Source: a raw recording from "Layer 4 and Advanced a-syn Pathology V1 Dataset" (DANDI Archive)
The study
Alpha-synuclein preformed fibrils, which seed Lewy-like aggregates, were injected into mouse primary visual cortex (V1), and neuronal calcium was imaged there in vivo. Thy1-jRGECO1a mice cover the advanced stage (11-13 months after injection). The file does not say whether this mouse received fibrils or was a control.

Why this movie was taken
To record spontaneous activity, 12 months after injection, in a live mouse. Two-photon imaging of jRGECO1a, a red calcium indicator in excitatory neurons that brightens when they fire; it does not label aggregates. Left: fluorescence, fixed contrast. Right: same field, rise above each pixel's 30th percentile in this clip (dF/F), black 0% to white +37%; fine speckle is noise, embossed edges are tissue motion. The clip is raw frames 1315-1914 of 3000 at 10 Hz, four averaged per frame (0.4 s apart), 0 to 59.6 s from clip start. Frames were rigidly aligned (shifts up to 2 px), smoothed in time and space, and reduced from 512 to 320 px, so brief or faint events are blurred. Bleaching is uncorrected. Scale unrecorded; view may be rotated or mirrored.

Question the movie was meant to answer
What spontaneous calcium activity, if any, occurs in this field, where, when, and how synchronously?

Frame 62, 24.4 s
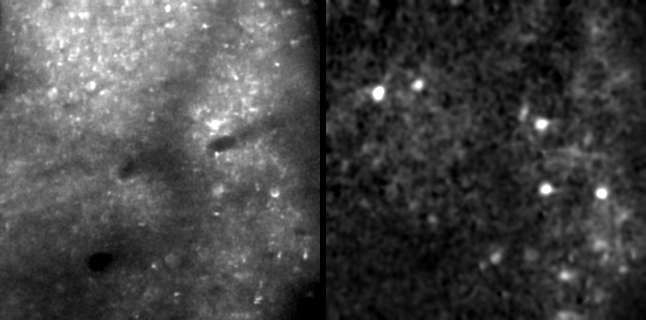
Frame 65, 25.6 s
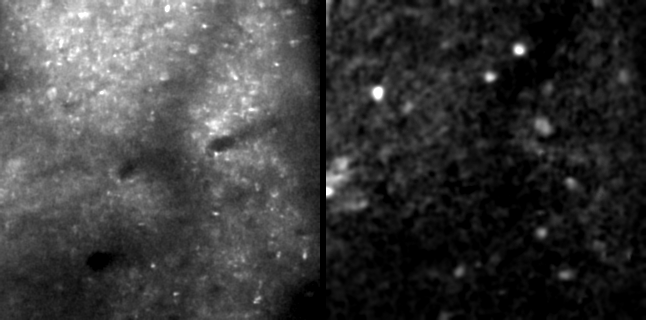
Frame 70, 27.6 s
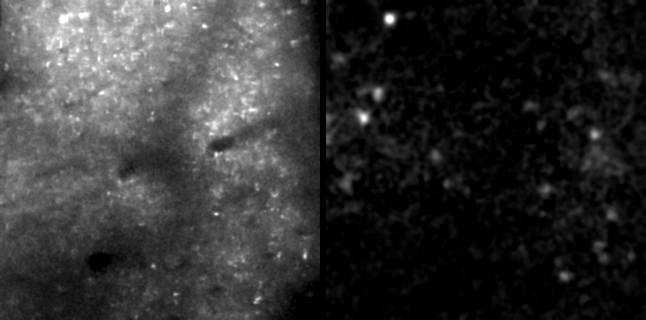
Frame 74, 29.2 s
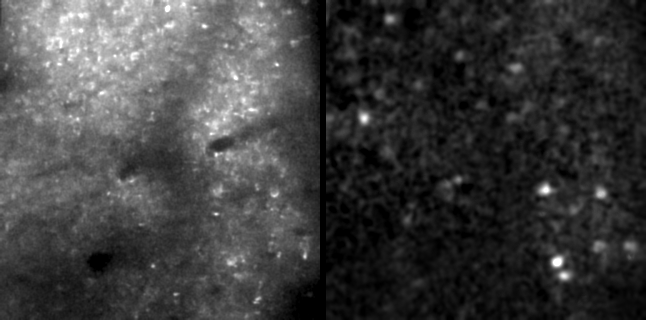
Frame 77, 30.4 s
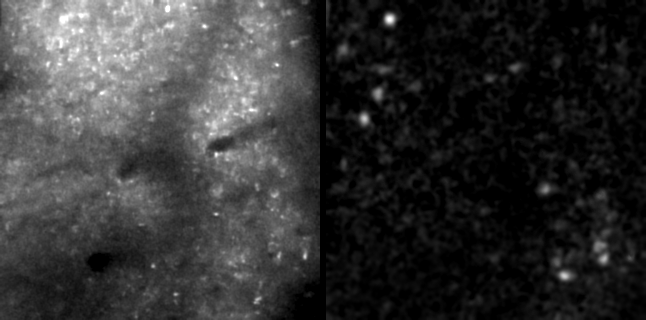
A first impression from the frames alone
The same spatially separated set of neurons is co-active in three episodes, including a near-silent one. Seen: the three cells below the vessel are active together at 24.4 s, at 28.8-29.2 s and again at about 47.6 s, by eye at the same positions. In the 47.6 s frame almost nothing else in the field is active, yet the distant cell from the 24.4 s burst also shows a faint trace. That cell is faint at 28.8 s and active at 30.4 s. Inference: a small recurring assembly could be hidden by the near-zero mean pairwise correlation, which averages over mostly unrelated pairs. The 47.6 s episode matters most, because a field-wide rise cannot explain it. Chance remains possible, since the cup-shaped cell is active in about a quarter of frames.

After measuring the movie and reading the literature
Three separate neurons light up together three times
In the visual cortex of a live mouse, three well-separated neurons brightened together three times in 25 seconds, once when little else was active, but many other trios in the same minute overlap at least as strongly, so a special group is not proven.

What could not be tested comes first. The clip holds 60 s of a 300 s recording, without behaviour or injection status, so recurrence in held-out time, the cause, and any link to alpha-synuclein are all open.

The sighting is real. Three cell bodies, below the oblique vessel (A), cup-shaped (B) and at the lower margin (C), rise together in 3 of 3 named episodes, at 24-25, 28-30 and 47-48 s, by 22-47% after neuropil subtraction. These are 3 of A's 6 events, 3 of B's 9 and 3 of C's 7; outside them the trio never coincides. The distant neuron D is not a reliable fourth member: all four are above threshold together in 1 of 3 episodes. Its last response, 8.5% against a background of 0.9 +/- 1.6%, is not pixel noise, though 2.7% of its other windows reach that level.

The near-silence is partly display. The field was 7.3% dimmer at frame 120, which blackens the rise-above-baseline panel. Local correction leaves a sparse but not extreme moment: three active sites against a median of 4.5. Structure was unchanged and most other dips do not light the set. Four-frame averaging and temporal smoothing widen events and favour overlap, but the shuffles inherit that width. They could also blur the apparent order, A then B then C in 3 of 3 episodes.

Is it an assembly? As a named trio it beats shuffles that keep each cell's activity (p = 0.015; 0.003 without thresholds) and, at lower thresholds, shuffles that keep the busy period (p = 0.004-0.007). But it was chosen after looking. Over all far-apart trios the probability is 0.147 or 0.031 depending on the shuffle, and 1 at strict thresholds. Without thresholds, 1,543 other trios do as well or better, where shuffles predict about 408. So the population is more coordinated than chance, while this trio is not singled out. A held-out test on episode 3 gave p = 0.21. Only A and C stay coupled outside the episodes (r = 0.43, p = 0.036).

I infer a small ordinary co-active set at about 45%, a shared brain or behavioural state at 27% and chance with selection at 25%. Excess recurrence of some kind appears in 2 of 4 other spontaneous movies, one of them field-wide synchronous; these same cells were not found elsewhere.

Recurring spontaneous ensembles and sequences are published for mouse visual cortex (PMC8376248), and a fibril study in another area found stationary correlations unchanged (PMC8643497). What is left is one candidate set in one clip.

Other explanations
1. Shared population state (arousal, whisking, running) with no specific set: about 27%. For: frame 62 is at the 99th percentile of active sites; the whole population has excess three-way co-activity (1,544 triples against 408 expected at the trio's level). Against: event permutation keeps the busy period and still gives p below 0.01 for the named set at lower thresholds; episode 3 is a sparse moment. Behaviour is not stored.

2. Chance overlap selected by eye: about 25%. For: 408 of 1,544 equally strong triples, about a quarter, are expected by chance; B is active alone in most of its 9 events. Against: A-C coupling outside the episodes.

3. Motion, focus or display: about 3%. For: the dip at frame 120 exaggerates silence and steepens structural contrast about 8%. Against: structure correlation there is normal (0.955, median 0.953); dips at frames 14, 21, 140 and 149 do not light the set.

4. One cell seen at several places: unlikely (under 1%). A, B and C are separate somata about 55-90 px apart with different solo events.

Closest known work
PMC8376248 (opened, passages read) is nearest: layer 2/3 visual cortex of awake mice. Spontaneous ensembles, detected against circular-shift surrogates, recur within and across sessions, and a supplement shows repeated temporal sequences. Same: small co-active sets in spontaneous V1 activity. Differs: 5-minute sessions over weeks, GCaMP6, no fibril study. What is left as new: only that a candidate set is seen in a jRGECO1a fibril-study mouse of unknown injection status.

PMC8643497 (opened, passages read): nine months after striatal fibrils, somatosensory layer 2/3; pairwise correlation raised during whisking, unchanged when stationary. Same: chronic fibril model and calcium-trace correlation. Differs: area, injection site, pairwise only, with behaviour and controls.

PMC9197391, PMC10774145, PMC4338011: search results only, not opened.

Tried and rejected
Automatic detection first missed B (skewness threshold; nearest site 25 px away), so A-E were forced in. A second automatic site set gave 4 recurrent triples against a null of 0.7; their membership was not listed, so this is not evidence for A-B-C. The A-C lag is not unique: tenth of 13,146 ordered far pairs, with 0-5 as strong in shifted data. The statistical significance of the A-B-C order was not tested; three repeats are too few. Same cells elsewhere: fields do not match. The full 3000 frames, behaviour and injection status were unavailable, so the decisive held-out test could not be run.

